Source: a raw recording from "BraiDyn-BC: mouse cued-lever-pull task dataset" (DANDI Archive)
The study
25 water-restricted, head-fixed mice learned over 15 sessions to pull a lever after a tone for water, while activity across the dorsal cortex was imaged. The same mice were also imaged at rest and, under anaesthesia, during sensory stimulation.

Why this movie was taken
It is one of many resting-state recordings, made before the first training day, with no tones or rewards and the lever free to pull. Awake female VG1-GC#53 (VGluT1-Cre::Ai162, 108 days old) has GCaMP6s in excitatory neurons, imaged through the intact skull; the signal is population activity, not single cells. Olfactory bulbs are at top, visual cortex at bottom, left hemisphere on the left. Left panel: blue-excited fluorescence, fixed contrast, motion-corrected. Right panel: blue minus violet dF/F against each pixel's 25th percentile in this clip, -4.5% (black) to +21.9% (white); some blood-flow signal remains on vessels. The clip is a 59.4 s excerpt, 199 frames about 0.3 s apart, each averaging 9 raw frames, so faster events are blurred. No spatial scale. Recorded: lever pull 53.8-53.9 s, lick contacts 53.8-54.0 s; load-sensor body movement (2 s means) highest at about 28-32, 42-44, 48-50 and 52-56 s. The clip was not chosen for its content.

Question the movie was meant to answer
How does activity across the dorsal cortex vary at rest, where, and does it relate to the animal's spontaneous movements?

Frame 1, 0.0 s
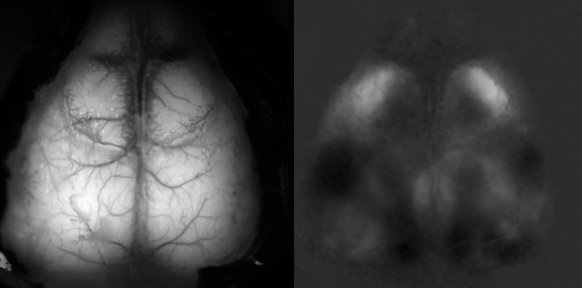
The dorsal cortex of an awake, resting mouse is seen here through intact skull, from frontal motor areas behind the olfactory bulbs, through somatosensory cortex, to visual cortex at the back, with retrosplenial cortex along the posterior midline. Excitatory neurons carry GCaMP6s: spikes open calcium channels, calcium binds the sensor, and fluorescence rises and then decays over roughly a second, so each pixel sums the cell bodies and neuropil of many neurons. In other work, callosal fibres, shared thalamic input and neuromodulators link these areas, making resting activity largely bilaterally symmetric and strongly coupled to movement and arousal. With no tone or reward, the recording asks which areas become active spontaneously and whether body movement accompanies them.

At the start, activity is regional rather than global. Anterolateral frontal cortex is strongly active in both hemispheres, probably including motor areas that serve the mouth and tongue, although no licking is recorded now. Retrosplenial cortex is weakly active as a pair beside the midline, while lateral, probably somatosensory, cortex and parts of posterior cortex sit below their low-activity reference. This symmetry suggests shared drive to the two frontal areas; one frame cannot show whether it is rising or fading, and residual blood-flow signal may deepen some dark patches.

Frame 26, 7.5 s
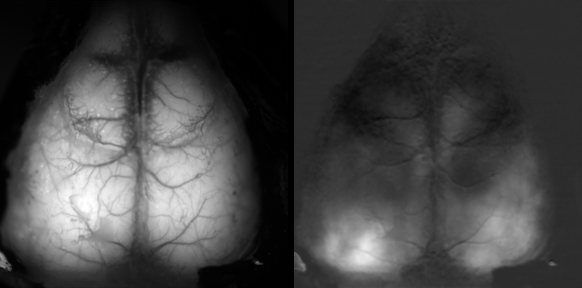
Excitatory activity has moved between distinct bilateral networks, which sometimes fire separately and sometimes together. The anterolateral frontal peak faded within 0.6 s and returned briefly at 1.8 s. By 2.4 s activity occupied a band across somatosensory and parietal cortex, together with the olfactory bulbs, perhaps reflecting a sniff. At 3.6 s frontal cortex was active while visual cortex was at its lowest, but at 4.2–4.5 s and again at 5.7 s frontal and visual cortex fired strongly together, the second time with retrosplenial cortex and with the lateral cortex between them low. Between these joint bursts, near 5.1 s, visual and retrosplenial cortex were active without frontal cortex, and at 6.3 s frontal activity outlasted the visual signal. Now visual cortex is strongly active, with its brightest focus in the left hemisphere, and frontal cortex has fallen.

Frontal and visual areas are therefore neither locked together nor strictly alternating. Callosal and thalamocortical links probably coordinate matching areas across hemispheres, while shared thalamic or arousal input could recruit both networks at once. The load sensor stayed at 0.7–0.8 of its session average from 4 s onward, so these bursts do not require large movements, though whisking or small facial movements could contribute.

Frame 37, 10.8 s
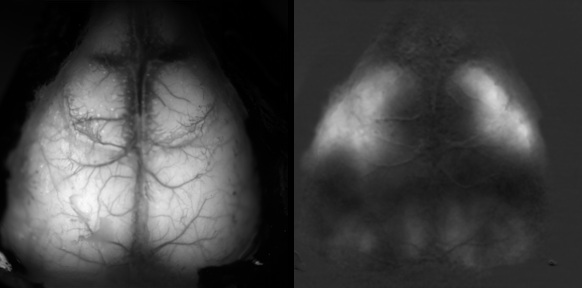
Excitatory activity again passes from visual to anterolateral frontal cortex, this time with a brief overlap. The visual burst had largely ended by 8.1 s, leaving weak medial frontal activity and, at 8.4 s, weak paired retrosplenial activity. From 8.7 to 9.6 s the cortex was mostly quiet apart from posterior foci that strengthened into a moderate visual rise at 9.3 s, while the olfactory bulbs became more active. Visual cortex fired strongly on both sides at 9.9 s, and anterolateral frontal cortex began to rise at 10.2 s while that burst was still near its peak. By 10.8 s the frontal signal dominates, extending into lateral, probably orofacial sensorimotor cortex, and visual cortex has fallen.

The cortex between them stays low, arguing against a wave spreading continuously across the surface. Long-range corticocortical links or staggered thalamic or arousal input are likelier. The visual peak has switched from left to right, so the hemispheres are coupled but not identical. The right visual signal falls from over 20% to under 2% within 0.6 s, quick beside the roughly 0.4–0.5 s half-decay reported for GCaMP6s mice (PMC4177405), so firing probably stopped abruptly. The calcium-independent light changed by only one or two percent, so blood flow does not readily explain the fall. The load sensor stayed low; small facial movements remain possible.

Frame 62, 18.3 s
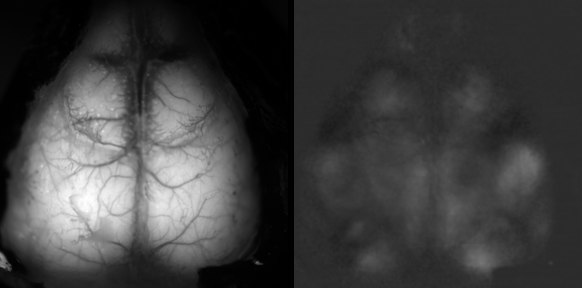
Excitatory activity goes from strong, shared frontal–visual firing to weaker, more local patterns, with one more frontal burst between. From 11.7 to 12.6 s anterolateral frontal and visual cortex are strongly active together on both sides, while the cortex between them stays low; the visual part peaks at 12.3 s, when retrosplenial cortex joins. As before, the two areas can be co-active, perhaps through shared arousal or thalamic input.

Most of the cortex falls quiet by 13.2 s, and the visual response at 14.4 s is only moderate and stronger on the right. At 15.9 s a focus appears almost only in left posterolateral cortex. Frontal and orofacial cortex then fires strongly on both sides at 16.5–16.8 s, with only weak visual and retrosplenial partners. At 18.3 s a right lateral focus dominates, with a faint left partner, as small medial frontal foci and retrosplenial cortex become weakly active and anterolateral frontal cortex drops. The right focus lies clearly forward of the mirror position of the earlier left one, so these are different fields, not one area changing sides. Both probably lie in or beside whisker somatosensory cortex, so one-sided whisker movement could drive them, but whiskers were not seen. The load sensor stays near 0.8 of its average from 12 to 18 s, so this reorganisation does not depend on large movements.

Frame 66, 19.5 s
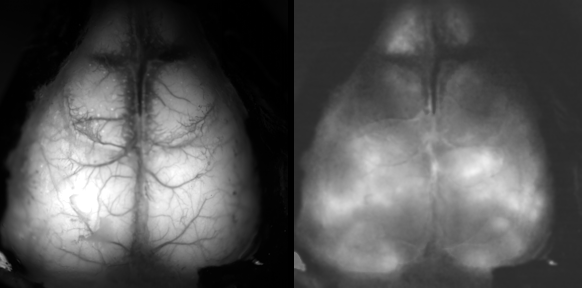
Excitatory activity switches from the one-sided lateral focus to a bilateral surge within about 0.6 s. The right focus, probably in whisker cortex, persists at 18.6 s while retrosplenial activity fades. At 18.9 s most of the cortex rises together, frontal areas included. By 19.2 s the rise concentrates in somatosensory and parietal cortex and the olfactory bulbs. At 19.5 s it is still growing and visual cortex has joined, while anterolateral frontal cortex has dropped back.

The paired medial peaks probably include limb and trunk somatosensory cortex. This resembles the 2.4 s pattern, suggesting a recurring state, perhaps a postural shift or limb movement with sniffing. The load sensor averages 1.3 of its session mean at 18–20 s after 0.8 in the preceding seconds, a modest rise below the listed peaks, so body movement probably accompanies the surge.

The midline sinus and its veins brighten from 18.9 s, a little more than the tissue beside them. Much of that light is probably scattered from active cortex, but the calcium-independent signal also rises there, so a movement or breath that reduces venous blood is likely. Over the cortex that signal changes little in the first 0.3 s, so the surge and its area-specific peaks are probably neuronal.

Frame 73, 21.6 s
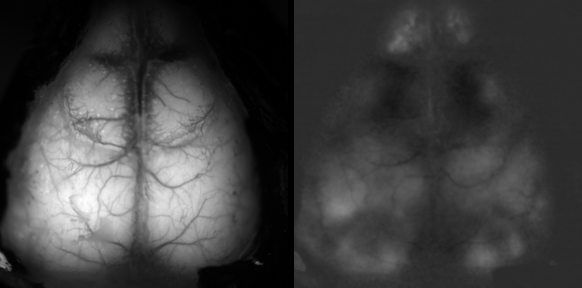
The somatosensory–parietal surge peaks at about 19.8 s and then subsides over roughly two seconds, so firing has probably dropped sharply and much of what remains is calcium being cleared and unbinding from GCaMP6s. The decline is uneven. Anterolateral frontal cortex is below its reference by 20.1 s, and the low zone reaches lateral cortex by 21.3 s. The paired medial areas, probably limb and trunk cortex, fade more gradually. A left lateral focus, probably whisker cortex, outlasts its right counterpart, which suggests continued one-sided input. Small visual foci and the olfactory bulbs also stay active, so the bulbs do not simply follow the neocortical decline; continued sniffing is possible.

The midline sinus and veins, bright at 19.5 s, are dark relative to tissue by 21.6 s. A delayed rise in blood volume after the surge would absorb more light in this way, so it may exaggerate the fall and the frontal lows, but the persistent local foci are probably neuronal.

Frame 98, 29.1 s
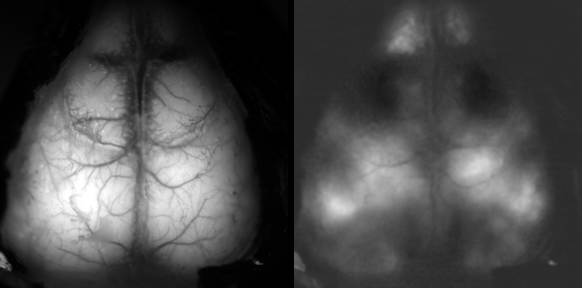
Excitatory activity switches from the frontal–visual–retrosplenial network to the somatosensory–parietal network, this time as the mouse moves. At 22.8 and 24.0 s anterolateral frontal cortex is strongly active with visual and paired retrosplenial cortex, while lateral somatosensory cortex and the olfactory bulbs are low. The parts then separate: at 24.3–24.6 s frontal cortex fires strongly again and retrosplenial cortex peaks while the visual signal drops below reference, so retrosplenial cortex can follow frontal cortex without visual cortex. Frontal activity weakens from 25.2 s and is gone by 26.4 s, leaving paired lateral foci and a right visual focus at 26.7 s. Somatosensory cortex then rises broadly at 27.9 s, and by 29.1 s it is strong in probable limb, trunk and whisker areas, with the bulbs active and anterolateral frontal cortex low.

This third appearance of the pattern coincides with the recorded 28–32 s movement peak, strengthening the idea that it reflects body movement. Touch and proprioceptive input probably drive it, though motor-related and arousal signals could contribute; the 2 s movement averages cannot show which came first. The midline sinus and veins again brighten at onset, as at 18.9 s, supporting a movement- or breathing-related change in venous blood.

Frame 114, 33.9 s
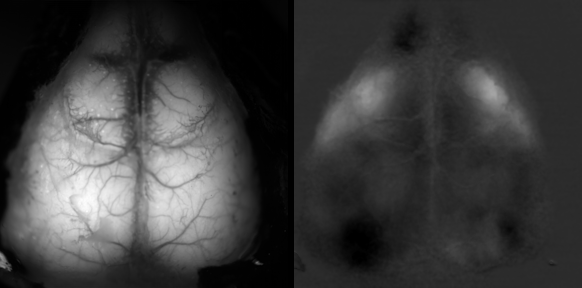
The movement-associated surge spreads to visual cortex, then gives way to the frontal–visual network as the 28–32 s movement peak ends. At 30.0 s probable limb, trunk and whisker areas peak and visual cortex fires strongly on both sides. In other work arousal and locomotion boost visual responses, so a brain-state signal has probably joined touch and proprioceptive input. The midline sinus and veins brighten again here, well after onset, so a second movement or breath is possible and part of the broad rise may be vascular.

The surge is fading by 31.5 s, with visual and left whisker foci lasting longest. By 32.4 s anterolateral frontal cortex has become active, while lateral somatosensory cortex and the olfactory bulbs are low. Visual cortex, first right and then bilateral at 33.0 s, drops below reference by 33.9 s, most deeply on the left, yet frontal activity persists into probable orofacial cortex. Frontal and visual areas therefore need not stay coupled; the frontal drive could reflect small mouth movements, though no lick is recorded.

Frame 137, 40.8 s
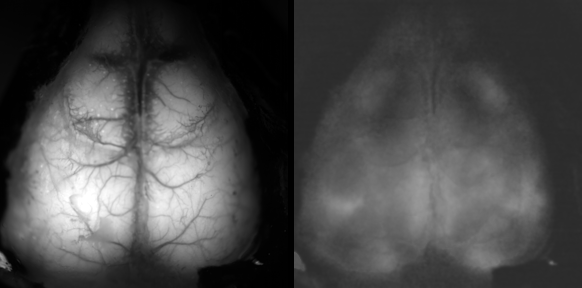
Excitatory activity passes through several networks before becoming broad across posterior cortex. As frontal activity weakens, visual cortex fires on both sides at 35.1–35.4 s. At 35.7–36.0 s it gives way to paired medial frontal areas with paired lateral foci, probably whisker cortex. Visual cortex then falls below reference at 36.3 s while the rest of the cortex is nearly quiet. By 37.2 s the medial frontal–lateral pattern returns, now right-dominant, much as at 18.3 s; the right visual area has recovered, but the left stays low until about 38 s. In other work whisker sensory and motor areas are reciprocally connected, so whisking could recruit both. The earlier pattern preceded a somatosensory surge, but here strong anterolateral frontal and probable orofacial activity follows in two bursts, at 38.1–38.7 and 39.3–39.6 s, so one state does not dictate the next.

By 40.8 s frontal activity has faded, and paired retrosplenial cortex, parietal cortex, medial visual areas and lateral foci rise moderately. This comes shortly before the 42–44 s movement peak, so rising arousal or movement preparation is possible. The midline sinus stays no brighter than the tissue beside it, unlike at the earlier surge onsets, so venous brightening does not readily explain the rise.

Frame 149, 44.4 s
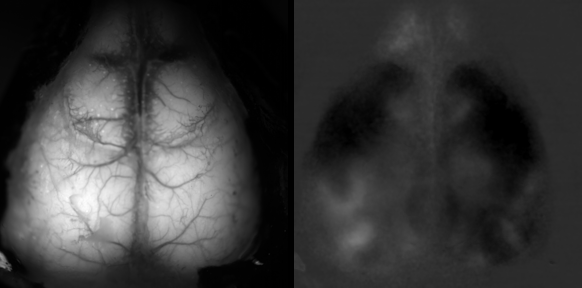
Excitatory activity passes briefly through the somatosensory–bulb pattern, fades, then bursts through frontal–visual cortex and moves backward as the mouse moves. At 41.1–41.7 s the posterior rise concentrates in lateral, probably whisker, and limb areas as the olfactory bulbs join and anterolateral frontal cortex dips, a weak version of the earlier surges. It has mostly faded by 42.0 s, so it did not simply build into the larger movement. At 42.6 s anterolateral frontal cortex fires very strongly on both sides, with visual cortex moderately active and the somatosensory cortex between them low. By 43.2 s frontal activity has largely gone, while visual, lateral and parietal cortex and the olfactory bulbs are active.

This sequence falls in the 42–44 s movement peak, so movement periods can include a strong frontal–visual burst as well as somatosensory–parietal activity. The frontal burst could be a motor command, perhaps orofacial, with touch and proprioceptive input following. The sinus and veins brighten with it, again suggesting movement or breathing.

By 44.4 s frontal and lateral cortex lie far below reference, probably from reduced firing exaggerated by blood-flow signal. Left visual and probable whisker foci persist, and small paired medial frontal foci appear.

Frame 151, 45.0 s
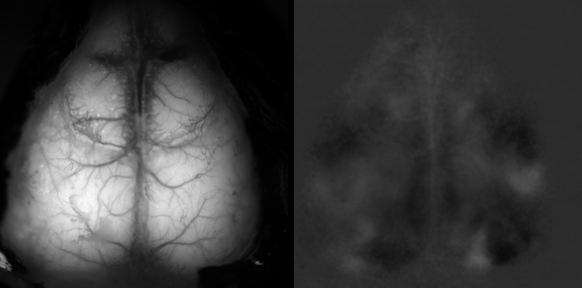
Excitatory activity settles toward its low-activity reference as the 42–44 s movement peak ends, while its remaining foci shift from left-dominant to right-dominant. Anterolateral frontal cortex recovers from its deep low to near reference within 0.6 s, without a burst, leaving lateral cortex just behind it still low. A slow blood-volume change would not readily clear this fast, so firing has probably returned to its resting rate, though residual blood-flow signal may still contribute. The olfactory bulbs fade too, perhaps as sniffing eases.

The left visual and probable whisker foci weaken at 44.7 s, as a small right posteromedial visual focus emerges. By 45.0 s a new right lateral focus is clear, probably in whisker or neighbouring somatosensory cortex. Sensory input to the two sides could alternate, but whisking was not seen. The right visual focus sits nearer the midline than the left one did, beside visual cortex below reference, so this is not a simple mirror-image transfer. Retrosplenial cortex stays low on both sides.

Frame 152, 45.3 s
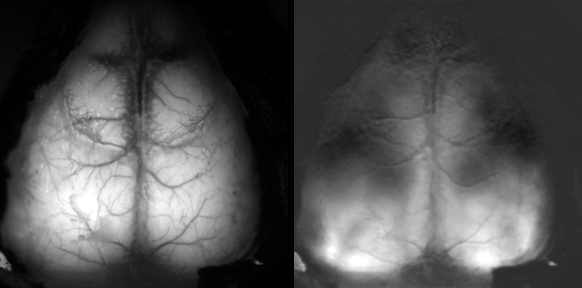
Excitatory neurons across posterior cortex fire together within one 0.3 s step, ending the quiet of 45.0 s. Visual cortex becomes strongly active on both sides, paired retrosplenial cortex rises along the midline, and posterolateral cortex, possibly including auditory areas, joins. The brightest right visual peak lies where the small posteromedial focus stood at 45.0 s, so that focus may have been the burst's leading edge, but the rest rises too quickly here to show any spread.

Medial frontal cortex rises moderately, while probable limb and orofacial somatosensory areas and the olfactory bulbs stay low. With no listed movement peak now, body touch is an unlikely driver. A thalamic or arousal signal, or visual input from an eye movement, is possible. The brain image shifts slightly, which brightens the edge material beside the skull, but so small a shift would alter the cortical signal by less than 1%. The calcium-independent light barely changes, so neither movement nor a light change readily explains a burst of 15–20%. The dark vessels are probably mainly less fluorescent than the active tissue around them.

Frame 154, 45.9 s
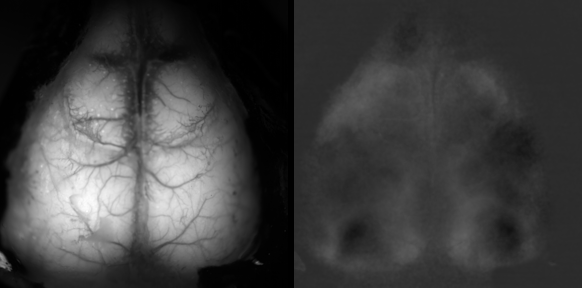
Excitatory neurons across posterior cortex end their burst almost as abruptly as they began it, and weak activity remains in anterolateral frontal cortex. By 45.6 s visual and retrosplenial signals have dropped sharply, while frontal cortex has risen moderately on both sides; by 45.9 s only its anterolateral rim stays above reference, more extensively on the left. This resembles the earlier visual-to-frontal handoff at 10.2–10.8 s, but much weaker.

Paired patches within visual cortex, possibly primary visual cortex, fall below reference while surrounding visual areas stay slightly active. These patches were already dimmer than their surroundings during the burst, so visual cortex did not fire uniformly. Local inhibition or reduced thalamic input could explain the lows.

A near-complete fall in 0.6 s is faster than the roughly 0.4–0.5 s half-decay reported for GCaMP6s mice (PMC4177405) would give. Earlier visual bursts, such as at 10.2 and 12.3 s, ended as quickly, and the calcium-independent light stays almost level here, so the fall is mainly a loss of calcium-dependent signal, not a light or blood-flow change. Firing probably stopped abruptly, and some active suppression is possible. Vessel outlines fade with the tissue signal, supporting their explanation as contrast against active cortex.

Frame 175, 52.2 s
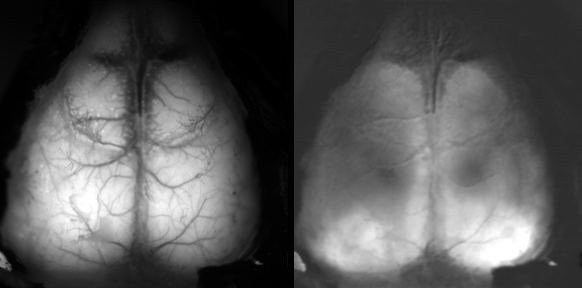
Excitatory neurons pass through a focal visual burst, a moderate movement-associated rise and a visual low before firing strongly across visual, retrosplenial and frontal cortex. After near quiet at 46.8 s, paired retrosplenial and medial frontal cortex rise at 47.1–47.4 s and a strong focus appears in left visual cortex, close to the one at 44.4 s and far stronger than its right counterpart. The olfactory bulbs and somatosensory–parietal cortex join at 47.7–48.0 s as the 48–50 s movement peak begins, perhaps with sniffing. By 49.2 s visual cortex is far below reference while anterolateral frontal cortex is moderately active. A brief rise in frontal and limb areas at 49.5 s, with sinus brightening, fades by 50.1 s.

Visual cortex leads the next sequence, firing on both sides at 51.0 s. Anterolateral frontal cortex takes over within 0.3 s, then visual cortex strengthens again from 51.6 s, with retrosplenial and medial frontal areas joining by 52.2 s. Paired probable limb areas stay lower, so limb touch is an unlikely driver; visual input or rising arousal is likelier, with movement preparation possible as the 52–56 s peak begins.

Vessels gain paired light and dark edges, indicating slight brain displacement, but a shift this small would change the cortical signal by less than 1%.

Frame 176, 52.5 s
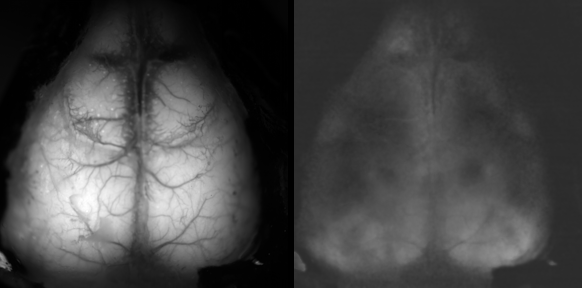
Excitatory activity drops steeply across the cortex within 0.3 s but keeps its regional layout. Visual cortex stays moderately active on both sides, with weaker retrosplenial activity along the midline, while medial frontal cortex falls close to its reference. The paired probable limb areas remain lower than visual cortex, so limb touch still does not appear to be strongly engaged, even though the 52–56 s movement peak has begun and the lever pull is about 1.3 s away.

Bound calcium should keep GCaMP6s bright for longer than this, and the paired vessel edges disappear at the same moment as the brain apparently returns to position. That shift is too small to matter much, and the calcium-independent light dims by only about one or two percent, against falls of roughly 7% in medial frontal and 13% in right visual cortex. Most of the fall is therefore calcium-dependent, and firing probably stopped abruptly in frontal as well as visual areas, though movement or blood flow may add a little.

The olfactory bulbs rise against this decline, mainly on the left, perhaps with a sniff, though breathing was not recorded.

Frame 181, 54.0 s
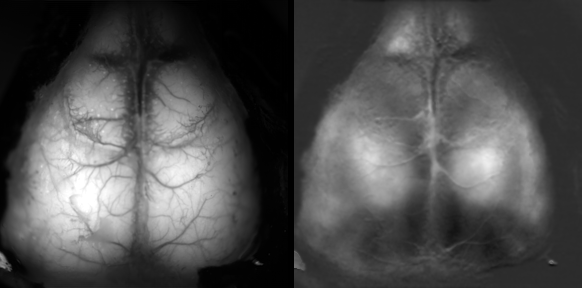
Excitatory activity switches from the visual–retrosplenial network to the somatosensory–parietal network, passing through a widespread low just before the mouse pulls the lever and licks. Frontal and lateral cortex are far below reference at 52.8–53.1 s, too fast a fall for GCaMP6s decay alone, so movement or blood-flow signal probably exaggerates it. Within this low, small paired foci grow beside the probable limb areas, brighter on the right. By 53.4 s activity covers probable limb, trunk and parietal cortex on both sides, and it keeps growing at 54.0 s as lateral, probably whisker and orofacial, cortex joins. Visual and retrosplenial cortex stay low.

The rise precedes the recorded pull at 53.8 s, so lever contact during the pull cannot have started it. Postural or limb movement already under way, or motor preparation, is likelier; licking may add to the later lateral rise. The olfactory bulbs stay active throughout, perhaps with sniffing. The sinus and veins brighten again, so movement or venous changes may inflate the surge, but not readily its paired peaks.

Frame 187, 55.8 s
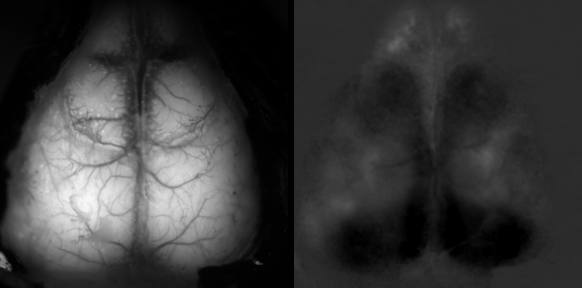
Excitatory neurons in the somatosensory–parietal network peak just after the pull and licks end, then activity subsides over about 1.5 s. Probable limb, trunk and lateral whisker–orofacial areas are strongest at 54.3 s, when touch and proprioceptive feedback could add to drive that began before the pull; slow GCaMP6s kinetics also delay the peak. The sinus and veins lose their brightness by 54.3 s while these areas stay high, strengthening the case that the surge is mainly neuronal.

Visual cortex joins late and weakly at 54.9–55.2 s, as in the 30.0 s surge, perhaps through arousal, while retrosplenial cortex stays low. Visual cortex then falls far below reference on both sides by 55.8 s, with retrosplenial and frontal cortex also low. The calcium-independent light in right visual and retrosplenial cortex hardly changes as they fall, so reduced firing is likelier than a blood-flow signal, possibly through local inhibition or withdrawn input. A right limb-area focus, weak left lateral activity and the olfactory bulbs outlast the decline.

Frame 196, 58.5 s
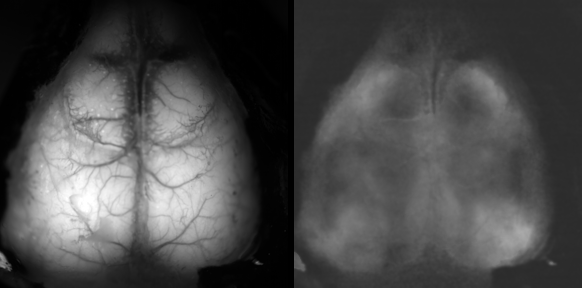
Excitatory activity returns to the visual–frontal network as the 52–56 s movement peak ends, and the two areas again join and separate. By 56.4 s visual cortex has gone from its deep low to strong firing on both sides, while lateral somatosensory cortex is far below reference and the olfactory bulbs have dropped. Anterolateral frontal cortex follows, clearly active by 57.0 s with moderate retrosplenial activity.

Visual cortex shuts down from within: paired central patches, possibly primary visual cortex, dim first at 57.0 s, and the low covers most visual areas by 57.6–57.9 s, when probable limb or parietal foci rise briefly and frontal activity lapses. Local inhibition or thalamic withdrawal could do this, although the calcium-independent light over visual cortex also dims by about 5% at 57.9 s, so a rise in blood volume or movement may deepen the low. Frontal cortex then peaks again, alone, at 58.2 s before visual and retrosplenial cortex rejoin at 58.5 s, more strongly on the right.

During both visual bursts the calcium-independent light stays near its reference level, and the brain shows no measurable displacement at 58.5 s, so the bursts themselves are probably neuronal.

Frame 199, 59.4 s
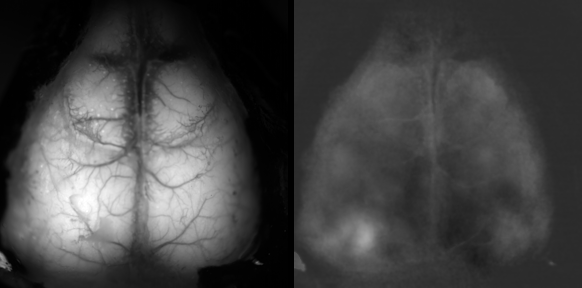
Excitatory activity leaves the shared visual–frontal–retrosplenial state and becomes focal within left visual cortex. By 58.8 s the right-dominant visual burst has halved and frontal activity has weakened, while probable limb or parietal areas rise slightly on both sides. The sinus and veins brighten then too, so a small movement or breath is possible. The visual fall is quick for GCaMP6s decay alone, but the calcium-independent light stays level and the brain does not measurably shift, so movement or light does not readily explain it; firing probably stopped abruptly.

By 59.1 s right visual cortex lies below reference and retrosplenial cortex close to it, while a small left visual focus has appeared. It grows strongly by 59.4 s, near the site of the 44.4 and 47.4 s foci, when lateral right visual cortex recovers weakly. Localised thalamic or corticocortical input probably drives it; global arousal or light would not readily produce one focus.

The clip ends without a listed movement peak. Somatosensory–parietal surges often accompanied movement, whereas visual and frontal bursts occurred both with and without it.

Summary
Excitatory neurons in this resting mouse moved repeatedly between mostly bilateral activity patterns, probably coordinated by callosal, corticocortical and thalamic links under arousal control. GCaMP6s reported their summed calcium, which outlasts spiking.

One pattern involved anterolateral frontal and visual cortex, often with retrosplenial cortex. Its parts fired together (4.5, 5.7, 12.0, 22.8, 42.6 s), in sequence (9.9–10.8, 51.0–51.3 s) or alone (frontal at 3.6 and 33.9 s). The other involved somatosensory–parietal cortex, usually with the olfactory bulbs (2.4, 19.5, 29.1, 48.0, 54.0 s). Touch, proprioceptive and motor-related input probably drove it, and visual cortex sometimes joined late (30.0, 54.9 s).

Between surges the cortex quietened or kept local, often one-sided activity: the left probable whisker cortex at 15.9 and 21.6 s and left visual cortex at 44.4, 47.4 and 59.4 s. Somatosensory–parietal activity rose by 53.4 s, before the recorded pull, and peaked at 54.3 s. Visual bursts often ended within 0.6 s, faster than GCaMP6s usually decays. At 45.3–45.9 and 52.2–52.5 s the calcium-independent light changed by only one or two percent, so abrupt loss of firing is likelier there than movement, light or blood flow alone.

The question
The movie answers this partly. It clearly shows that resting activity varies by area and within seconds, mostly symmetrically (0.0, 12.0, 29.1 s) but with one-sided foci (18.3, 44.4, 59.4 s).

The link to movement differs by network. Across the 2 s bins, load-sensor movement rose with activity in probable limb cortex (correlation about 0.6) and the olfactory bulbs (0.8), fell weakly with anterolateral frontal activity (about -0.4), and was almost unrelated to visual activity (about 0.15). Somatosensory–parietal surges fell within movement peaks at 29.1, 48.0 and 54.0 s; the 19.5 s surge fell in a smaller rise (1.3 of the session average), and that at 2.4 s came after one. Frontal–visual activity occurred both with movement (42.6 s) and without it (5.7, 12.0, 22.8 s). Large movement is therefore not required for frontal and visual bursts.

The 2 s movement averages, 0.3 s frames, single minute and residual artefacts prevent firm conclusions about order or cause. Small facial movements were not reported.

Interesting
1. The olfactory bulbs usually rose with somatosensory–parietal surges (19.2, 29.1, 48.0, 54.0 s) and were low during several frontal–visual episodes (22.8, 32.4, 56.4 s). The bulb–limb coupling also appeared in three other recordings from this dataset, but the opposition to frontal cortex did not. Sniffing may accompany body movement. I am fairly sure of the bulb–limb pairing, less of its cause; nasal airflow recording and temporary naris block would test it.

2. A left visual focus appeared in nearly the same place at 44.4, 47.4 and 59.4 s, each time without an equal right focus. It may reflect local visual input, an eye movement or internally generated activity. I am confident of the asymmetry and unsure of its origin; retinotopic mapping, eye tracking and recordings in darkness would separate these.

3. Frontal and lateral cortex fell far below reference near movement (44.4, 52.8–53.1 s). This could be active inhibition, withdrawn input or haemodynamic signal; in other work GFP alone changed by about 1% when mice began to run (PMC12119086). I have low confidence in a purely neuronal cause; electrical recordings of excitatory and inhibitory neurons, plus imaging in GFP control mice, would help.

